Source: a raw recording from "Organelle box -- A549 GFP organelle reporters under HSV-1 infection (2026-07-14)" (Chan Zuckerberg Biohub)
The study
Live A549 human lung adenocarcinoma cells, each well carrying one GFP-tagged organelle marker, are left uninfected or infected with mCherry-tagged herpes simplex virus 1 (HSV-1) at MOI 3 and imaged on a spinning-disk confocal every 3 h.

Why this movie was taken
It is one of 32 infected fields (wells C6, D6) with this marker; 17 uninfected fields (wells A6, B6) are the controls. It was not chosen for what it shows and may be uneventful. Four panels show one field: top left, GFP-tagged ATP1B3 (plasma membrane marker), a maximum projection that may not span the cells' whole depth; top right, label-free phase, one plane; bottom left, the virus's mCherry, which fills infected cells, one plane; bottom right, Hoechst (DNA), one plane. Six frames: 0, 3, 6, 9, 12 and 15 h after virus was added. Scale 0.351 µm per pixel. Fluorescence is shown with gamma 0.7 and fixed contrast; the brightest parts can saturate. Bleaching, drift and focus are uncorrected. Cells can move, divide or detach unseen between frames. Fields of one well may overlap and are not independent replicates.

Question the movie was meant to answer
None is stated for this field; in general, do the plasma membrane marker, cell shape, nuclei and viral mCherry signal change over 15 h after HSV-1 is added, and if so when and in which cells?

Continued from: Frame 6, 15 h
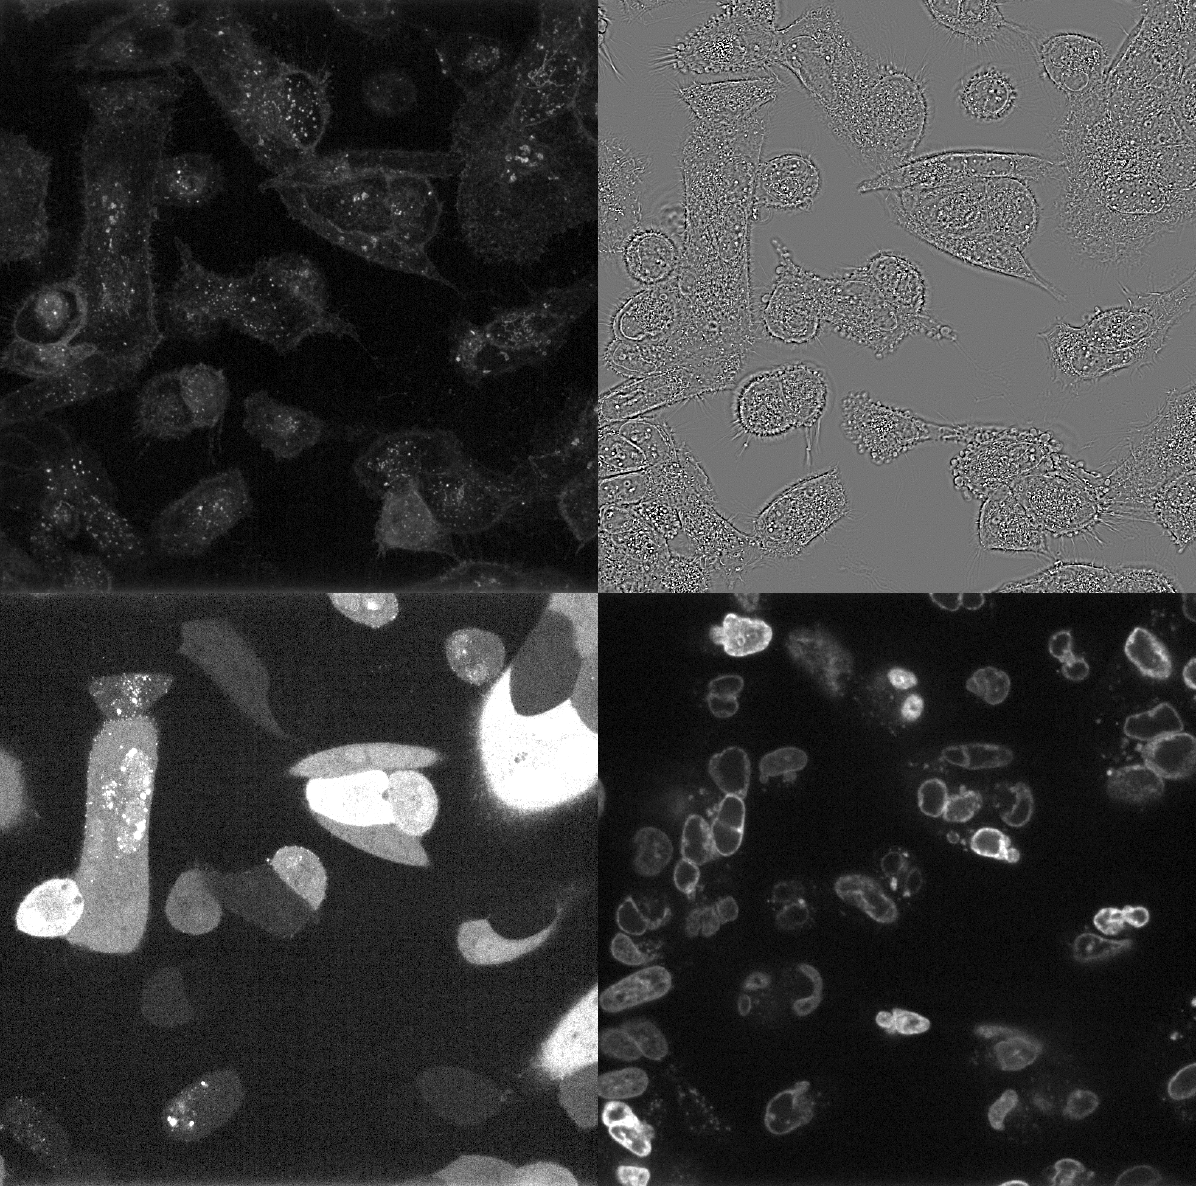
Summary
HSV-1 delivers its DNA to the nucleus, and its genes then drive replication and remodel the host. ATP1B3 pairs with Na,K-ATPase α subunits and travels to the cell surface. At 0–3 h the A549 cells migrated and spread with no detectable mCherry. By 6 h a few cells expressed it. Expression strengthened by 9 h and spread to more cells at 12–15 h, from late expression of the inoculum or secondary infection. From 6 h, many nuclei showed chromatin rims around DNA-poor interiors, consistent with viral replication compartments. The sheet opened from 6 h as cells retracted, rounded or blebbed, including mCherry-negative cells; cell-free area rose from 9% at 3 h to 33% at 15 h. Loss of contact was not uniform: the upper cluster's contact with the flank cell, missing at 12 h, was re-established at 15 h. One mCherry-negative cell probably divided at 6 h without fully separating. At 15 h two upper-left cells had become one mCherry-filled column, probably by fusion. ATP1B3 stayed at surfaces and in puncta, though its signal fell to about a third.

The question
The movie and its controls answer much of it. mCherry clearly changes: absent at 0 and 3 h, present in a few cells at 6 h, brighter at 9 h, and widespread but very uneven at 12 and 15 h. Hollow, rimmed nuclei rise from none at 0–3 h to nearly half of in-focus nuclei at 15 h, mostly in positive cells; in three uninfected fields they stay at 0–4%. Sheet opening is also infection-associated: gaps close in those fields, but widen in this and two other infected fields. Cell by cell, shape follows mCherry only loosely, because negative cells also retract and some positive cells stay spread. ATP1B3 dims about equally with or without virus by 3 h, so that early loss is not viral. Later it falls to about a third in all three infected fields but only to 60–85% in uninfected ones at 15 h. Infection thus adds a loss, similar in mCherry-positive and -negative areas; lower synthesis, removal from the surface or changed cell thickness could each cause it.

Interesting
1. *Probable fusion, 12–15 h.* The ATP1B3 border vanishes and mCherry fills both former cells, while only the nuclei toward the upper end are strongly mCherry-loaded, suggesting glycoprotein-driven fusion. Confidence is moderate: fusion is rare in most HSV-1 infections (PMC5962101), overgrowth is possible, and these cells already contained several nuclear profiles at 12 h. Faster imaging with two differently labelled cell populations, with and without gB-blocking antibody, would test it.

2. *Large mCherry bodies in nuclei, and tubular ATP1B3.* In the contracted lower cell, mCherry specks at 12 h and large bodies at 15 h lie inside the nuclear outline; the upper-left cell's brightest bodies also mostly overlap its hollow nuclei. The reporter may collect in or beside replication compartments. Confidence is moderate for the overlap, low for the cause: vesicles indenting the nucleus would look similar. The ATP1B3 tubules over the lower nucleus are mostly gone by 15 h and come from a projection, so their link is unproven. ICP8, lamin and LAMP1 staining with z-stacks would help.

3. *Cells wrapping or enclosing others.* Crescent-shaped cells or nuclei appear from 0 h, so infection is not required; entosis or simple crowding could explain them. Confidence in the shapes is high, but low for true engulfment. Three-dimensional imaging and ROCK inhibition, compared between infected and uninfected wells, would test this.

